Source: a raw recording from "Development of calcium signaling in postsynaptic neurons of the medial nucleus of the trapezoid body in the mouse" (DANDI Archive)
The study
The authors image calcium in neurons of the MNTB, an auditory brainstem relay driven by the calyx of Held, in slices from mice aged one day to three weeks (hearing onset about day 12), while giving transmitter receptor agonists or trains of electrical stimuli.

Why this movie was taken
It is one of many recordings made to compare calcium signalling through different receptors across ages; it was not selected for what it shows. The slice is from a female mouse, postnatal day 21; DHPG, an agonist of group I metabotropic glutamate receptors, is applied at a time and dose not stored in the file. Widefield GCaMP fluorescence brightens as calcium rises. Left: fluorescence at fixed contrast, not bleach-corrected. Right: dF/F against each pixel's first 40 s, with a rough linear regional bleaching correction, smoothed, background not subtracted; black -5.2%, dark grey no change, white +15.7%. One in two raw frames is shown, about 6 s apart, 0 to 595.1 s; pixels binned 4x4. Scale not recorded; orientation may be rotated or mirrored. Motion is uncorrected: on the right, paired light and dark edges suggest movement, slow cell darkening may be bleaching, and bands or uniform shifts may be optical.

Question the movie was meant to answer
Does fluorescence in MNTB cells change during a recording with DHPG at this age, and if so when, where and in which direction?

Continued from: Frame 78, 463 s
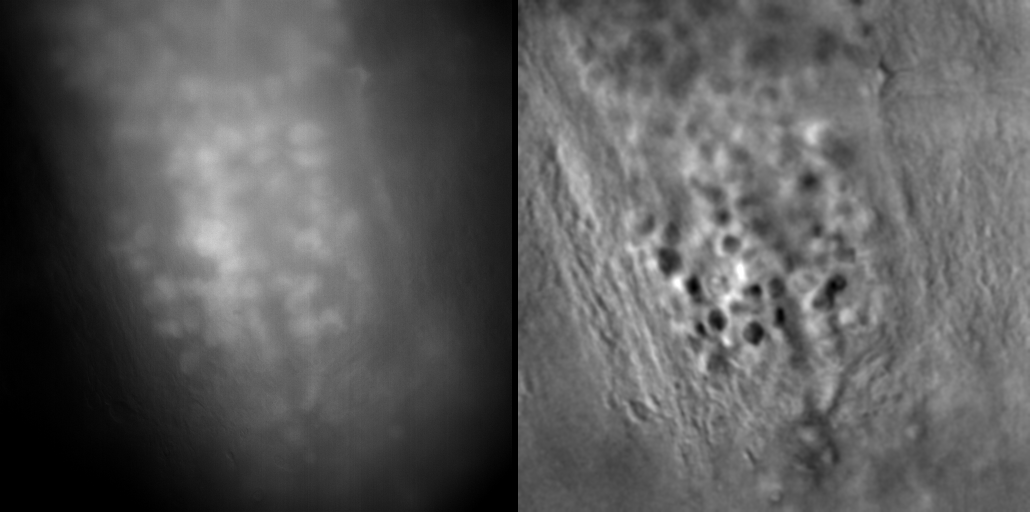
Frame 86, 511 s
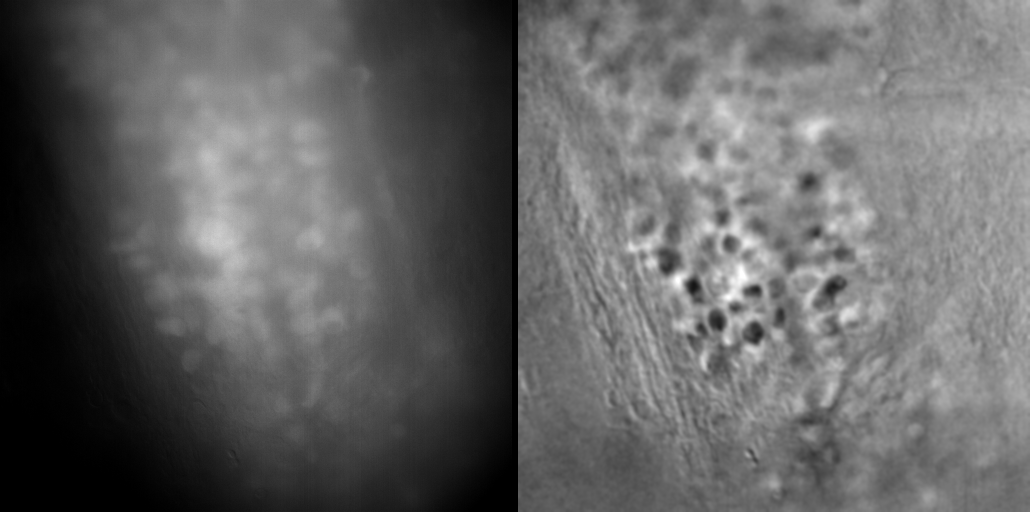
The MNTB shows no convincing new calcium response through 493 s: candidate somata hold their levels or drift down, and dark-centred neurons keep their pattern. The change comes at 505 to 511 s, when fibre and soma edges fade and tissue well outside the nucleus lightens as much as the nucleus does. The slice is sliding back, by about a tenth of a soma's width, so this is not a collective calcium rise.

Near the border of the hazy end, the dark patch weakens as the slice relaxes, as a displacement edge should. The pale area beside it becomes more diffuse, and the soma itself no longer stands above its surroundings once the slide is allowed for. What remains is probably out-of-focus light rather than a calcium plateau.

On the flank opposite the brightest cell, a mottled patch spanning several somata stands out more by 505 to 511 s. Neighbouring neurons could be raising calcium together through mGluRs, but the patch strengthens just as the tissue shifts, so displaced or defocused light is at least as likely.

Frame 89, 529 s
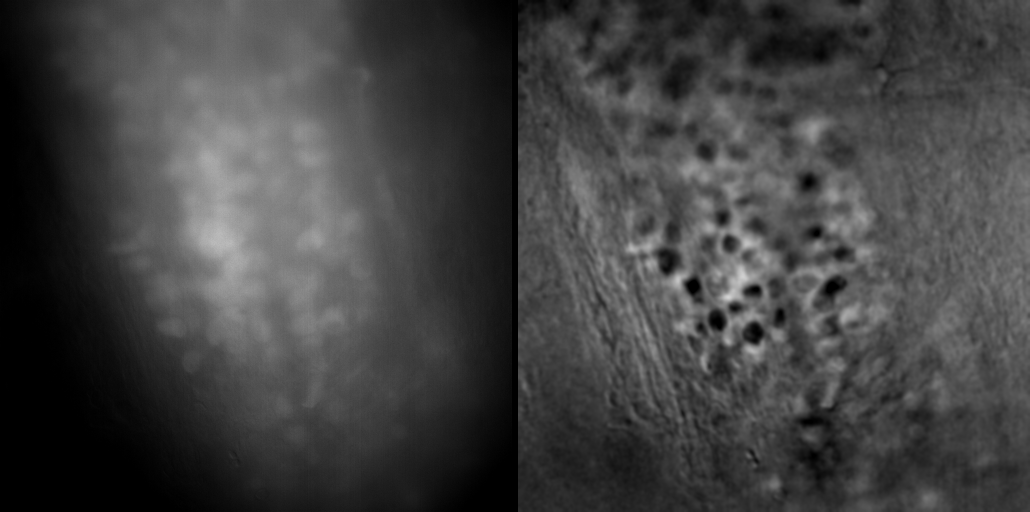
The MNTB neurons show no convincing new calcium response from 511 to 529 s. Candidate somata keep nearly the same contrast with their neighbours through 523 s. At 529 s the nucleus, fibres and cell-poor tissue all darken by about 3% within a single 6 s step, so this is an illumination or other optical change, not a shared fall in calcium.

The pale area near the border of the hazy end is still lighter than its surroundings under that darkening. It is wedge-shaped rather than a clean cell body, the rounded dark area beside it persists, and the soma itself shows no excess once displacement is allowed for, so displaced or defocused light is the likelier source than calcium.

The mottled patch on the flank opposite the brightest cell also persists without growing. It encloses greyer, soma-sized centres, which weakens the idea of neighbouring somata filling with calcium together; out-of-focus light or signal between the cells fits at least as well. Nothing new points to DHPG.

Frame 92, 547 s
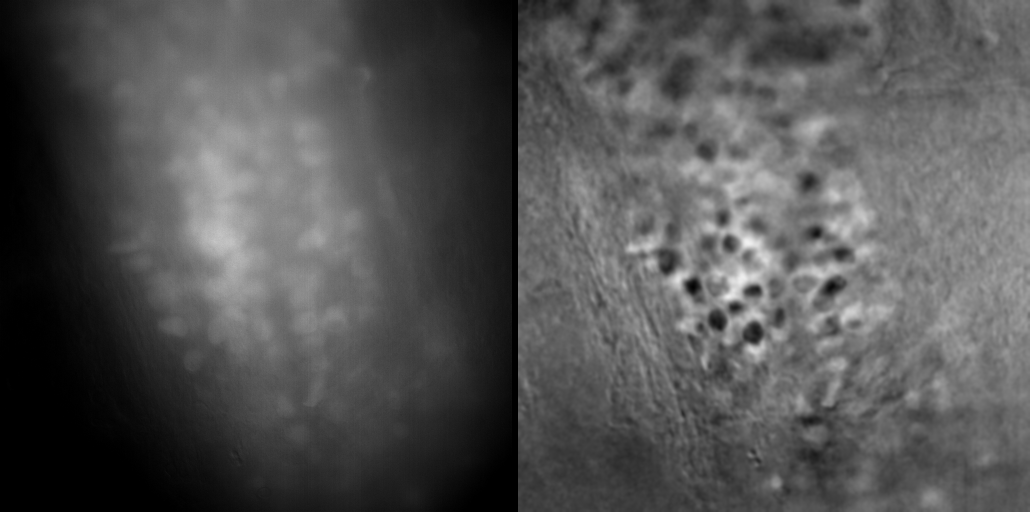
The MNTB shows no convincing new calcium response from 529 to 547 s. From 541 s, tissue outside the nucleus lightens together with the somata, while paired edges along the fibres soften. This fits an optical change with slight slice or focus movement, reversing the darkening at 529 s, rather than neurons filling with calcium together.

Against that rising background, the pale wedge near the border of the hazy end keeps about the same contrast and does not spread, so a calcium plateau there remains unproven. The mottled patch on the flank opposite the brightest cell looks brighter by 547 s but keeps its greyer centres, so the gain is mostly shared with its surroundings.

Two blurred, soma-sized areas closer to the hazy end stand out slightly more at 547 s. Slow rises in single neurons are possible, but the increase is barely beyond the general lightening. Dark-centred neurons keep their pattern, and nothing here points to a DHPG response.

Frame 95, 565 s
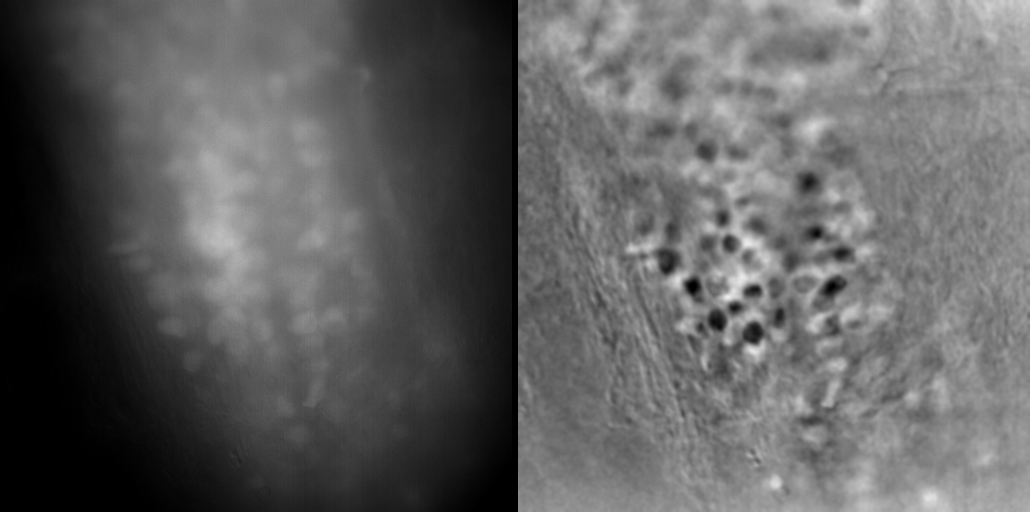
The MNTB's calcium signalling is essentially unchanged from 547 to 565 s: no new soma rises convincingly and there is still no collective response. Through 559 s, the candidate neurons and mottled flank patch keep their shapes and their contrast with neighbouring cells. By 565 s both ends of the field lighten within one 6 s step, while the middle of the nucleus and the tissue beside it darken slightly. Because these changes cross cells, fibres and cell-poor tissue together, they are optical rather than calcium rising in some neurons and falling in others.

The blurred pale areas at the ends therefore gain brightness mostly from their surroundings, which gives no added support for slow rises there. Dark-centred somata with pale rims also persist unchanged, as expected from lasting displacement or focal offset plus bleaching. A steady calcium plateau in a few cells cannot be excluded, but nothing here shows a fresh mGluR-driven response, even this late in the recording.

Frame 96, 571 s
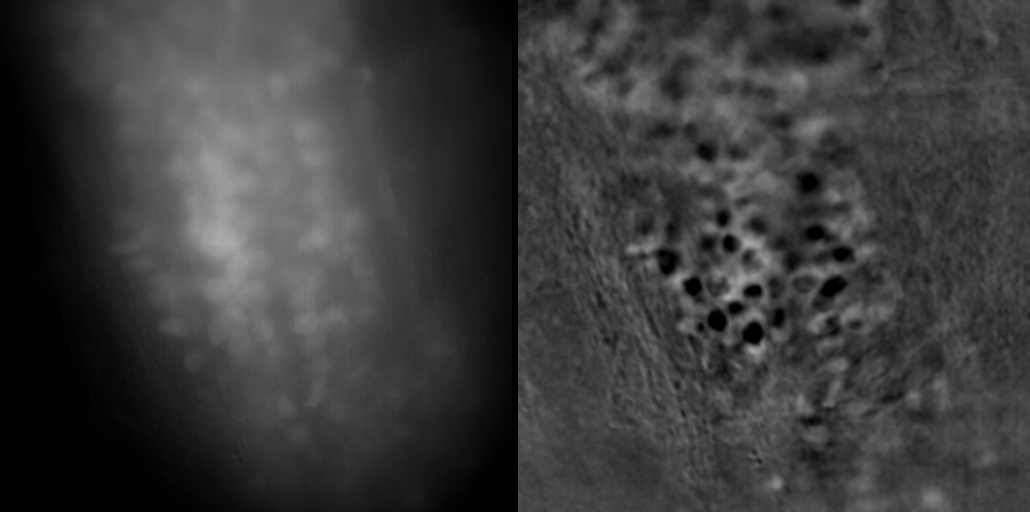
The MNTB shows no new calcium response between 565 and 571 s. The principal neurons, the fibres and the cell-poor tissue beside the nucleus all darken together within one 6 s step. A real fall in calcium would follow the GCaMP-filled somata and depend on each cell's own extrusion and store reuptake, so this shared drop is almost certainly optical.

The dark-centred neurons look blacker only because the same drop pushes them to the bottom of the display range; their outlines and pale rims are unchanged, so they have not lost more calcium. The pale wedge near the border of the hazy end and the mottled flank patch dim with their surroundings but remain paler than them. That leaves a steady calcium plateau there possible but no better supported, and nothing in this step points to a DHPG response.

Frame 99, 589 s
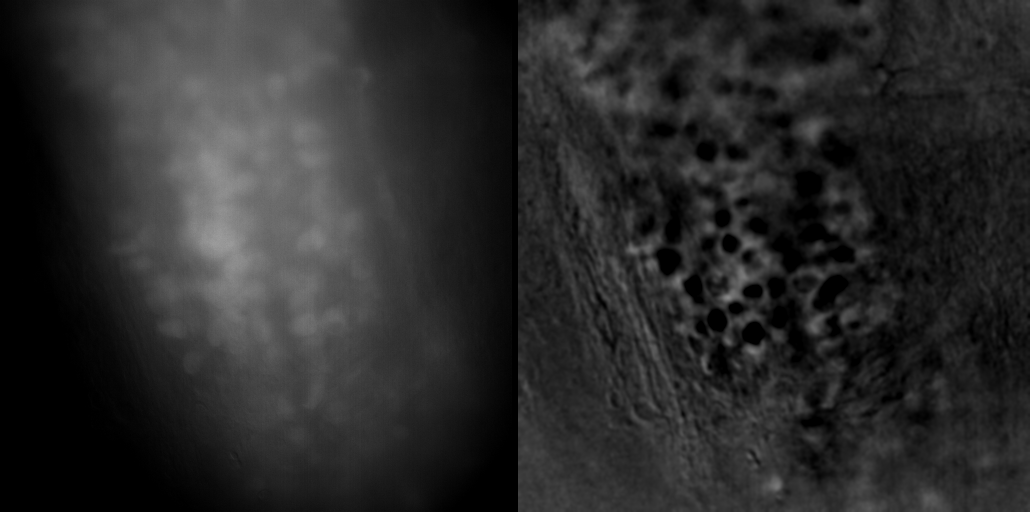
The MNTB neurons still show no new calcium rise. Little changes at 577 s. By 583 to 589 s the nucleus and the cell-poor tissue beside it darken together by about 3%, while fibre edges along the opposite border sharpen and part of that tract lightens. Renewed slice or focus movement, together with an illumination change, explains this better than signalling.

More somata on the flank opposite the brightest cell now appear as dark discs, including one against the pale wedge near the hazy end. The darkening seems to follow cell bodies, so a calcium fall needs considering. Measured against their immediate surroundings, however, the somata are no dimmer than before this step: the shared drop has pushed cells that were already the darkest to the bottom of the display range. Their accumulated dimming is deepest in the cells that stood out most at the start, as expected from bleaching and defocus.

The wedge and the mottled flank patch dim but remain paler than their neighbours, which adds nothing for a calcium plateau. Near the end of the recording, no collective DHPG response has appeared.

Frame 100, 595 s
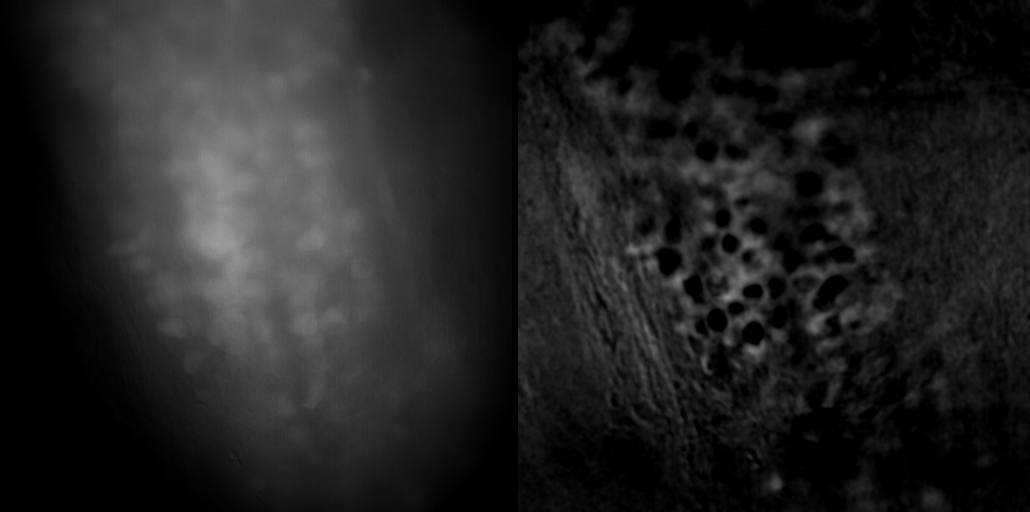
The MNTB ends the recording without a new calcium response. Between 589 and 595 s both ends of the field darken sharply, through hazy somata, fibres and cell-poor tissue alike, while the middle of the nucleus and the tissue beside it lighten slightly. No pattern of calcium extrusion or release would cross these tissues together, so the step is optical, the reverse of the one at 565 s.

Dark-centred neurons in the middle keep their outlines and pale rims, and the pale wedge and mottled flank patch gain little beyond their surroundings.

Overall, the principal neurons show no collective rise or fall attributable to DHPG: the typical soma never exceeds its surroundings and ends about 1% below them. About seven slow, staggered whole-soma brightenings between 48 and 132 s, one at the hazy border from about 222 s and two on one flank from about 283 s remain plausible single-cell calcium rises, mGluR-driven or spontaneous. Weak mGluR coupling to somatic calcium at P21 could explain the absence of a shared rise, but small responses may be hidden by movement, focus drift and bleaching, and the application time is unknown.

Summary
MNTB principal neurons relay calyx of Held input as precisely timed inhibition. DHPG acts on group I mGluRs, which can release stored calcium through Gq, phospholipase C and IP3; in MNTB neurons they also raise excitability, and mGluR5 on the calyx enhances spontaneous glutamate release (PMC7674593). At 0 s the somata were sharply defined, with no obvious activity. From about 48 to 132 s about seven somata brightened as whole bodies, one after another, by roughly 2% (the strongest, beside the brightest cell, 5%) and faded over tens of seconds to minutes. These rises survive alignment of the slowly sliding slice. A soma at the border of the hazy end rose from about 222 s, and two on the flank opposite the brightest cell from about 283 and 301 s; the first of these was still about a third above baseline at 427 s. The pale patch left beside the brightest cell after about 200 s, and the bright spot at the hazy border from about 391 s, were mostly spread light and displacement. From about 156 s many somata became dark centres with pale rims, fitting focus drift and bleaching better than falling calcium. Swings shared with cell-poor tissue, including the slow one peaking at 234 s, the step at 391 s and the final darkening, were optical or came from the bath.

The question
The movie answers it only partly. Fluorescence changes, but there is no collective calcium rise or fall attributable to DHPG: across about 70 somata the typical cell never exceeds its surroundings. The best candidates are sparse, slow increases in single somata, at about 48 to 165 s and 222 to 403 s; either mGluR activation or spontaneous activity could cause them. Widespread somatic darkening cannot be read as falling calcium: it is deepest in the cells that stood out most at the start, and the darkening of the last 30 s is shared by tissue outside the nucleus. Two other P21 recordings and one P7 recording with DHPG show no collective somatic rise either, and one of the P21 slices has similar scattered early brightenings. Without the application time, a before-and-after comparison is impossible. A large, sustained, synchronous response is unlikely; a small or defocused one is not excluded.

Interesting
1. Somata darken while the space between them stays relatively pale (258 to 595 s). Focus drift with bleaching is most likely; neuropil calcium or tissue swelling is possible. Confidence in a biological cause is low. Z-stacks with a calcium-insensitive second fluorophore, plus a vehicle control, would separate these.

2. The slow candidates start at different times, scattered across the nucleus. Nucleus and cell-poor tissue also lighten together from about 120 s and return by about 270 s; other DHPG recordings of this set show a field-wide glow starting at about 130 to 150 s, which could mark the solution change. If so, most of the early rises came before the drug and are spontaneous, but that timing is a guess. Confidence is good that several are calcium rises, low that they are mGluR-driven. Timed DHPG with mGluR1 and mGluR5 antagonists, with and without tetrodotoxin, and a drug-free recording of equal length would test this.

3. A broad, lobed pale patch grows beside the edge soma from about 350 s and slowly fades after about 390 s. It could be dendritic or, if GCaMP is expressed there, astrocytic calcium; defocused light is at least as likely. Confidence is low. Two-photon imaging with cell-specific GCaMP, plus IP3-receptor block or store depletion, would identify its source.

